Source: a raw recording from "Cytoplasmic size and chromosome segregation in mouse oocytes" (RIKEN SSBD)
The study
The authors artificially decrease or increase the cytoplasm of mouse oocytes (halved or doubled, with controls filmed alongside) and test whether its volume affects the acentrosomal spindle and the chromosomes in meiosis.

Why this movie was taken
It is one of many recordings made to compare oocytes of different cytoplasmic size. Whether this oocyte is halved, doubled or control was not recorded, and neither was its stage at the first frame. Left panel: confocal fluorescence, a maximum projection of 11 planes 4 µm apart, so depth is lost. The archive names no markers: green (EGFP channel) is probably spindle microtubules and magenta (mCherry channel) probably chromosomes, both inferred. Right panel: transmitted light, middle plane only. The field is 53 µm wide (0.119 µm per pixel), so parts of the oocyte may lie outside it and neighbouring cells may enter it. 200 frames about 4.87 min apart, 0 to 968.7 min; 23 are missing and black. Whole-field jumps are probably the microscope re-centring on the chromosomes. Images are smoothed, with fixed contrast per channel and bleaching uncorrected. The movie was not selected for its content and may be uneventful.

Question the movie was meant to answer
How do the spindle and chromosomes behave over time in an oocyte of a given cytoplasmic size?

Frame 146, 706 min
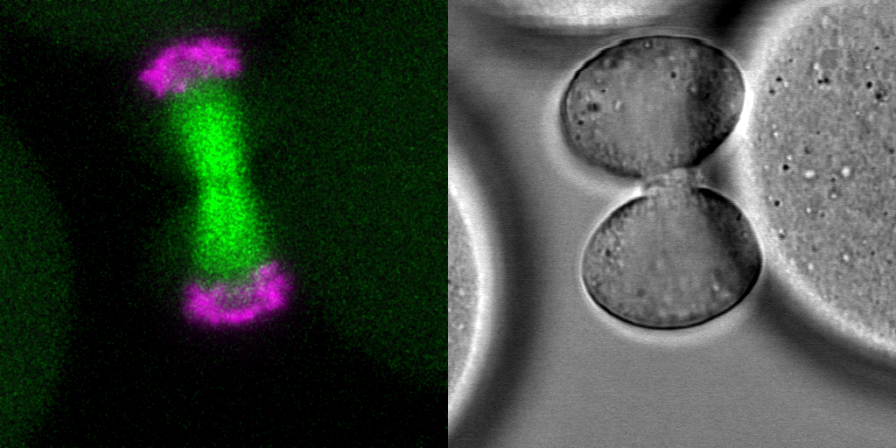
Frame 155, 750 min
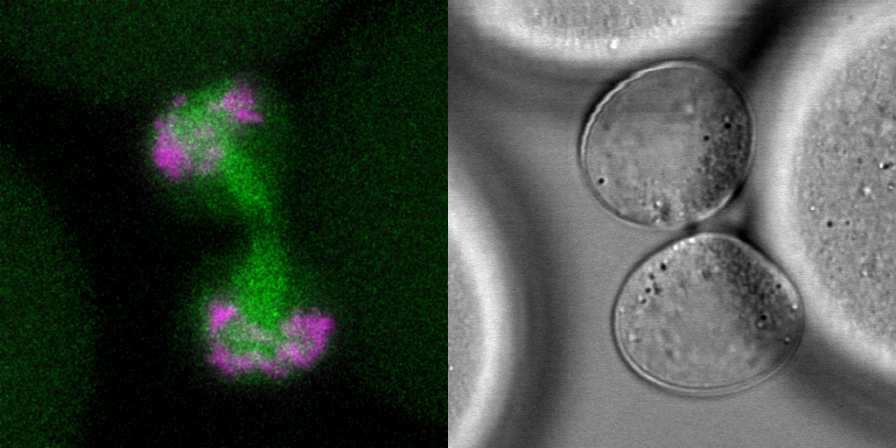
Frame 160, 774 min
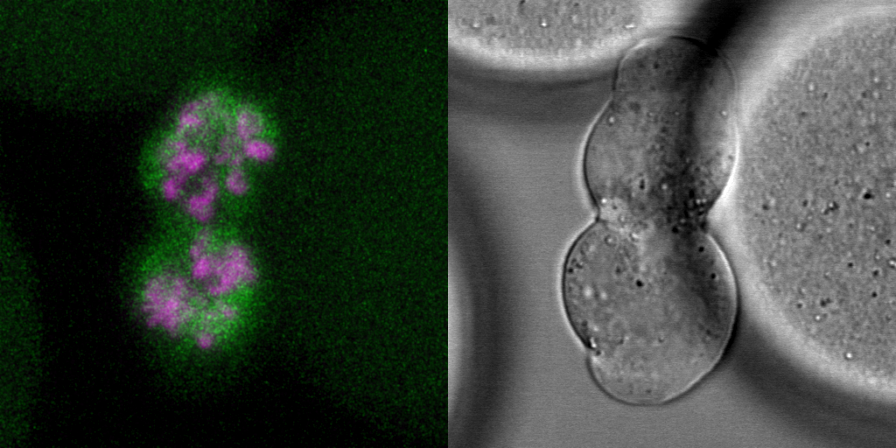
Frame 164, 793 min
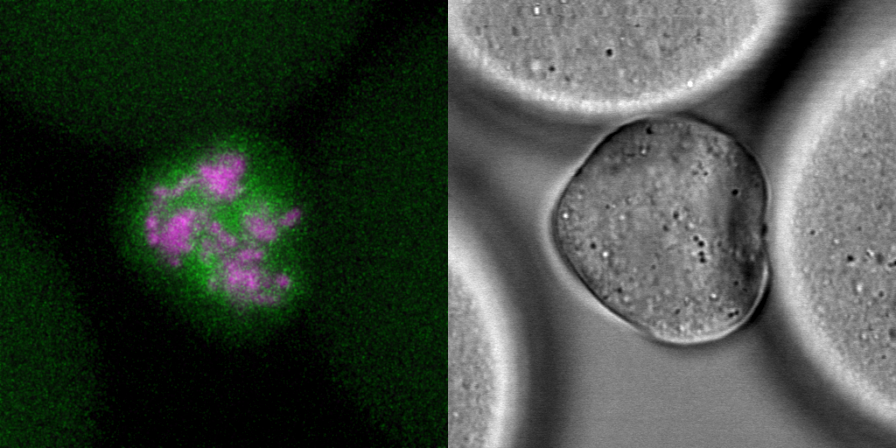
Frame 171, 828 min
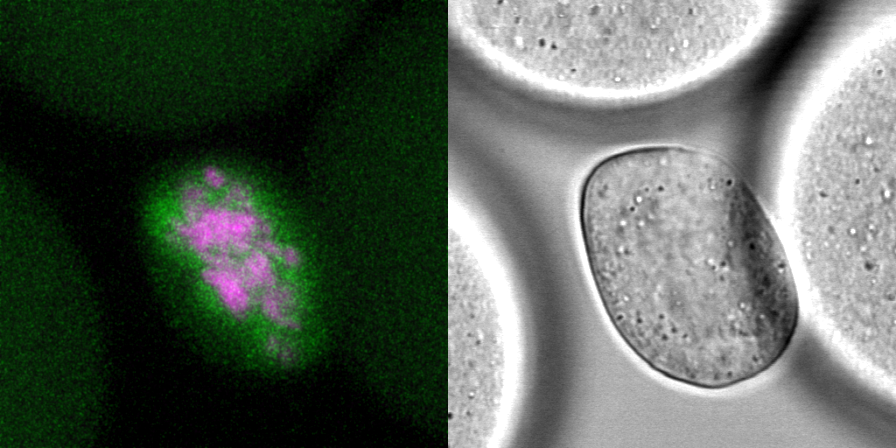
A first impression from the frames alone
A nearly complete furrow reopens as the midzone is lost. Seen: the presumed-tubulin midzone narrows to a 3-4 µm waist, dims and bends by 745-750 min, the neck then widens, and one rounded cell remains by about 793 min. Chromatin stays condensed and both sets gain new microtubules as this happens. Known: midzone microtubules sustain RhoA signalling and ring anchoring. Inference: re-entry into a meiosis II-like state may have dismantled the midzone before abscission, so that cell-cycle timing caused the regression. A late abscission defect in a tiny cell is an alternative.

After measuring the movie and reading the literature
Expelled spindle's cell half-divides, then fuses back
In one mouse egg cell, a small cell that had pinched off with the division spindle and apparently all the chromosomes began to split in two, but the split stalled at a neck about 6 micrometres wide and reopened after the microtubule bundle in the neck had almost vanished; why it reopened was not tested.

What could not be tested comes first: cause. There is one cell, no marker of the ring, RhoA or CDK1, and no perturbation. Midzone loss without reopening was seen in 2 of 2 comparison divisions, which counts against a simple 'midzone lost, so furrow reopens' account.

What is seen in 1 of 1 expelled cell is clear. Between 623 and 628 min the spindle left the oocyte inside a small cell. Magenta totals before and after agree well enough to exclude a large share of chromosomes left behind. The chromosomes separated within it and two equal lobes formed. The midzone peak fell from 189 to 41 between 706 and 755 min while green over both chromosome masses rose four- to five-fold, so bleaching is excluded. The neck was about 6 µm from 716 to 759 min wherever it was in the imaged plane, then widened from 759-769 min to about 20 µm by 779 min. One cell holding both sets remained. The midzone therefore dims first, by roughly 50 min. The first reader's 3-4 µm was the tubulin waist, and the membrane neck was wider, so the furrow was less complete than stated.

In two other movies an ordinary polar body forms, the midzone goes and microtubules return at the chromosomes, and the polar body stays apart; in one its chromosomes overlap the oocyte spindle in projection, but the chromatin total does not double. The microtubule switch came at about 105 min after anaphase here, 78 and 96 min there, so it was not early. Constriction, by contrast, was late: a tubulin waist of about 4.3 µm was reached at about 90 min, against 57 and 48 min.

My reading, an inference, is that a slow, still-open furrow lost its midzone on the usual schedule and then gave way. A furrow that was failing in any case fits almost as well, and since this furrow had at least as much time as the others, I rate the two nearly equal. Cortical blebbing is weaker, because blebs appear after widening starts. Projection cannot have produced the reopening, which is visible in a single transmitted-light plane.

The record's abstract does not mention this; the paper was not found, and its text and figures are unread. The nearest paper opened, PMC7162913, describes expulsion of all chromosomes under low nocodazole in meiosis II. What is left as new is a single meiosis I case in which the expelled spindle divides and its furrow reopens. Failed cytokinesis is itself a familiar event.

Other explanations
1. Primary furrow, ring or bridge defect in a small detached cell; midzone loss is scheduled and coincidental. For: slow and stalled constriction before the midzone is gone, more time than in the other two, 0 of 2 normal divisions regress. Against: the neck held its width for about 30-40 min and opened only after midzone loss. About 40%; these data barely separate it from the favoured explanation.
2. Mechanical reopening by cortical contraction or pressure from neighbouring oocytes. For: lobes elongate and bleb at 774-779 min and touch neighbours. Against: blebs follow the start of widening. About 10%.
3. Lobes overlapping in projection, or fusion of two already separate cells. Against: single-plane transmitted light shows common cytoplasm across a widening neck and then one outline; tubulin spans the neck to about 750 min. About 5%.
Phototoxicity or poor health may lie upstream of any of these.

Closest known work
Nearest opened: PMC7162913 (passages). Low nocodazole in meiosis II makes all oocyte chromosomes leave in the second polar body. Same: whole chromosome complement expelled. Differs: drug, meiosis II, no segregation inside the polar body and no reopening in the passages read. Left as new: one undrugged (as far as the record says) meiosis I case in which the expelled spindle divides and the furrow reopens.
PMC10654508 (opened, passages): mouse meiosis I midbody timing; late telophase at 2 h 20 min, metaphase II spindle at 3 h after anaphase onset, with abscission suggested around then. Same: cytokinesis finishes close to meiosis II entry. Differs: normal divisions.
PMC3878103 (opened, passages): MKlp2 inhibition, cytokinesis starts but does not complete. Differs: drug, arrest.
PMC6168559 and PMC7341875 (opened, passages): post-anaphase spindle migration into the protrusion; no whole-spindle loss or regression in the passages read. A reference in the first (Yang 2010, not opened) is titled as Aurora-C deficiency causing cytokinesis failure in meiosis I.
PMC12800424 (abstract only): ring defects and cytokinesis failure in enlarged embryos. Differs: large, not small, cells.
PMC10979585 (opened, introductory passages) and PMC3179692 (opened, passages): midbody and furrow induction in oocytes; no such event seen there.

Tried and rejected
Bleaching as cause of midzone dimming: rejected, green at chromatin rises over the same frames. Saturation: early green is clipped (299 or more pixels until frame 147, 75 at 148, 0-3 from 150), so early peaks are underestimates; this cannot create the fall. Missing frames hiding the order: only 149 is black in 146-164. Maximum projection: green and magenta lose depth, and a set lying over another would be under-counted; the reopening itself is seen in single-plane transmitted light, but the plane misses the neck at about 735-750 min. Polar body of L42 merging back: checked because its chromosomes overlap the oocyte spindle in frames 128-129. The oocyte magenta total afterwards is 588-722, above the single set (425-550) but below both sets together (about 890-1090) or the pre-anaphase value (1222-1343); about 20 separate chromosomes are seen at frame 160 and faint polar-body chromatin at the left from frame 174. A merge is not supported, though the polar body leaves view for a time. L14 sets stay separate to frame 139 with oocyte totals 532-650 against 520-540 before, apart from touching in frames 131-132. Automatic minimum neck width: noisy, not used. Tubulin FWHM after 735 min: faint, not used. Automatic waist in L42 frames 106-109: tilted spindle, not used. Premature re-entry into meiosis II: not supported.

